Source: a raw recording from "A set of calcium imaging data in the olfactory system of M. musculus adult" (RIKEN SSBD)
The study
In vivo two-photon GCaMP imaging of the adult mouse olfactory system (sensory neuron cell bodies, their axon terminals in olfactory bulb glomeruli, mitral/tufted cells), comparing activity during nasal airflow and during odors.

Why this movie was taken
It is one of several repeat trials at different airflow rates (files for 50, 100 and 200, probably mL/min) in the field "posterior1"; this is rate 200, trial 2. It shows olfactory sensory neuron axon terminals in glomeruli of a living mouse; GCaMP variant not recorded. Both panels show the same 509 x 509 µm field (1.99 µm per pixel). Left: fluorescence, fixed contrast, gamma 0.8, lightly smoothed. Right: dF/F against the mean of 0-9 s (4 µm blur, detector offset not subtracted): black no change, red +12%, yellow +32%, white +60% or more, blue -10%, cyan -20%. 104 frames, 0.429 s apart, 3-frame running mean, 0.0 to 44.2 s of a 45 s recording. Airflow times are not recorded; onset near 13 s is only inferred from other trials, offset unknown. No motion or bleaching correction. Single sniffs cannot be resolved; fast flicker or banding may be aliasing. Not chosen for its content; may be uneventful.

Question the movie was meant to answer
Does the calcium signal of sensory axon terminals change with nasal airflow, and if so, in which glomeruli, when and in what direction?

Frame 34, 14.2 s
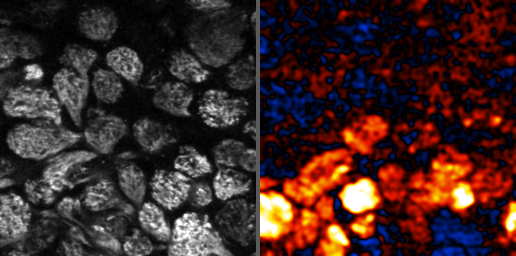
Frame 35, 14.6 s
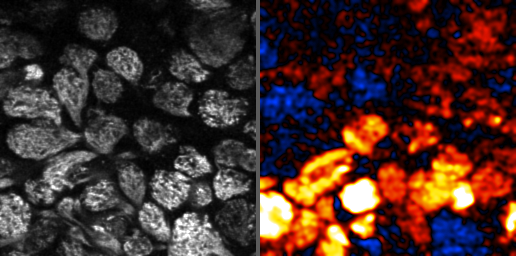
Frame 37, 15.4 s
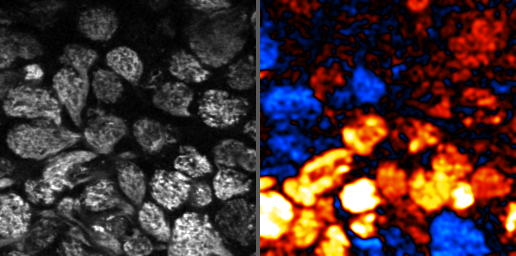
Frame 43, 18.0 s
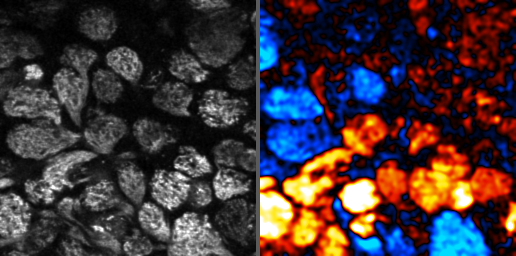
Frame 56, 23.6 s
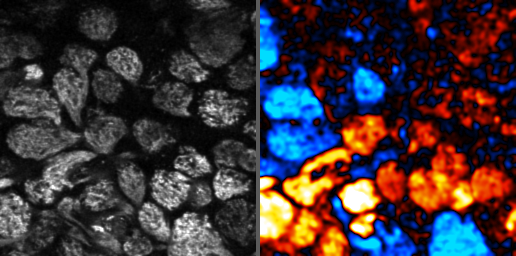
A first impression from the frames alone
Suppression of axon terminals builds for about 6 s, slower than the same field clears calcium after excitation ends. Seen: these glomeruli sink as units from 14.2-15.4 s and reach a floor (13-18% below baseline) only at about 20-23 s. After about 23.5 s, the excited fibrous and left-margin terminals lose half their signal within about 1.5 s and are near baseline by 30 s. Known: GABA-B inhibition of these terminals develops within hundreds of milliseconds. Inference: if clearance and indicator kinetics are similar across glomeruli, neither a single abrupt stop of tonic firing nor one step of GABA-B inhibition explains so slow a fall. A progressive process is suggested, such as slowly falling firing in the nose as airflow removes ambient odorant or hyperpolarises the cells, or accumulating inhibition. Off-kinetics near baseline may be slower than from a high level.

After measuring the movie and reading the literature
Airflow dims some smell-nerve endings after a delay
In one imaged field of a mouse, strong airflow through the nose dims six groups of smell-nerve endings about one second later than expected from how fast their excited neighbours fade when the air stops, so the apparent six-second slide is mostly a short delay plus ordinary slow loss of signal.

What is not tested comes first. Valve times, bulb blockers, cell bodies in the nose and a zero-flow trial are all missing, so the cause of the suppression stays open.

Olfactory sensory terminals carry calcium without added odour, and airflow lowers it in some glomeruli while raising it in others. The first reader saw the lowered ones sink for 6 s and inferred a progressive process.

The dimming is real. Six of six regions fall 18-30%, without drift or the loss of texture that defocus would give. It recurs in five of five other movies.

The speed claim is half right. Time to a floor was compared with time to a half. Measured alike, suppression takes 2.3-3.0 s to half against 0.8-1.8 s for excitatory decay, but at 90% the ranges overlap.

I used measured excitatory off-curves as the field's own clearance plus indicator. An abrupt stop at flow onset does not fit; a lag of about 1 s, or a second stage of about 1.5 s, does. At rate 200, 23 of 24 region-by-trial lags exceed the 95th percentile of a control made from 11 inverted excitatory decays. Boxes drawn without response selection agree in 15 of 15 cases, and 45 of 45 sub-blocks lag, so neither selection nor averaging within regions made it. The three-frame mean is symmetric and common to both curves.

Several measurements pull the other way. The slowest excitatory curve reduces the lag to 0.5-1.1 s, and a flow onset at 13.7 s would reduce it to 0.3-0.8 s. At rate 100 only 2 of 6 regions, and at rate 50 only 4 of 6, exceed the control. Several excited glomeruli slow down near baseline. Adding a small excited waveform also fits, although no region visibly rose first, and dark surrounds did not brighten enough.

So at rate 200 the start is late or briefly ramped, and a process progressing over 6 s is not needed. A delayed single step, GABA-B included, is not excluded. As to cause, lateral inhibition would naturally follow excitation, yet round upper-centre keeps its depth at rate 50 after excitation has adapted, which favours the nose for that glomerulus; simple washout should be faster at higher flow and is not. These are inferences.

The data are one field, apparently one animal, at 0.43 s per frame. The nearest work opened, PMC7335155, reports inhibitory OSN responses to odours; what is left is the lag under airflow. The likely source, Iwata et al. 2017, could not be opened, and may plot the dimming.

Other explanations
1. Abrupt synchronous stop with slower clearance or indicator kinetics near baseline (0.2). For: late excitatory tails up to 5.6 s. Against: all 11 excitatory kernels, the slowest included, still leave a lag of 0.5 s or more in 6 of 6 regions; excitatory decays of only 0.2-0.3 dF/F have t50 of 1.1-1.6 s.
2. Brief excitation hiding early suppression (0.3; can coexist). For: adding about +0.1 of the excited waveform fits to near noise. Against: no region rose at 13.2-14.3 s, 0 of 6; all were slightly negative, -0.003 to -0.017; dark shells rose by at most 0.0044 of ROI F0. A transient exactly cancelled by suppression, or light from above or below, is not excluded.
3. Cause: lateral inhibition in the bulb, GABA-B or D2 (0.3). For: follows excitation; the oval and left-margin minima are transient at 50 and 100, where excitation fades. Against: round upper-centre keeps -0.26 at rate 50 while 8 of 9 excited regions are at or below baseline by 20-23 s.
4. Cause: suppression in the nose (0.4). For: round upper-centre floor -0.25 to -0.31 at all three rates. Against simple washout: the fall is no faster at higher flow.
5. Drift, focus, bleaching (under 0.03): checks.

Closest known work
Nearest opened: PMC7335155 (passages): inhibitory responses in mouse OSNs, more easily detected in glomeruli than in cell bodies, with GABA-B and D2 discussed as circuit alternatives. Same: inhibition of OSN signals seen by calcium imaging. Different: odours, no onset kinetics in the passages read. Left as new: the lag of airflow suppression behind excitatory off-kinetics in one field at rate 200. It cites Inagaki et al. 2020 on OSN inhibition, not available. Others opened in part: PMC7378796, sniff-locked OSN input, cites Iwata 2017; PMC8059884, suppressive and slow glutamate signals in glomeruli during odour; PMC6597857, tufted-cell suppression by clean air; PMC10733964, GABA-B block of vomeronasal terminal calcium; PMC11021479, PMC7073388 and PMC8422849, nothing matching.

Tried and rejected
Free single-exponential fits: unstable because 10 s of flow truncates them (tau 0.15-5.8 s). Six-second progressive fall: not needed once a lag is allowed. ROI selection bias: regions were first picked by late dimming in the main trial; hand-drawn boxes with only a brightness threshold, tested in the other three rate-200 trials, give 0.9-1.5 s in 15 of 15 (5 regions). Regional averaging: 45 of 45 sub-blocks lag. Three-frame mean: symmetric and applied to both curves, so it blurs but should not create a lag. Lag shrinking with flow: dropped as a claim, because several traces recover during flow at 50 and 100, so a step model fits them poorly, and only one trial per rate was opened. Recovery fits: unstable; half-recovery 2-16 s, and not reached in two cases.

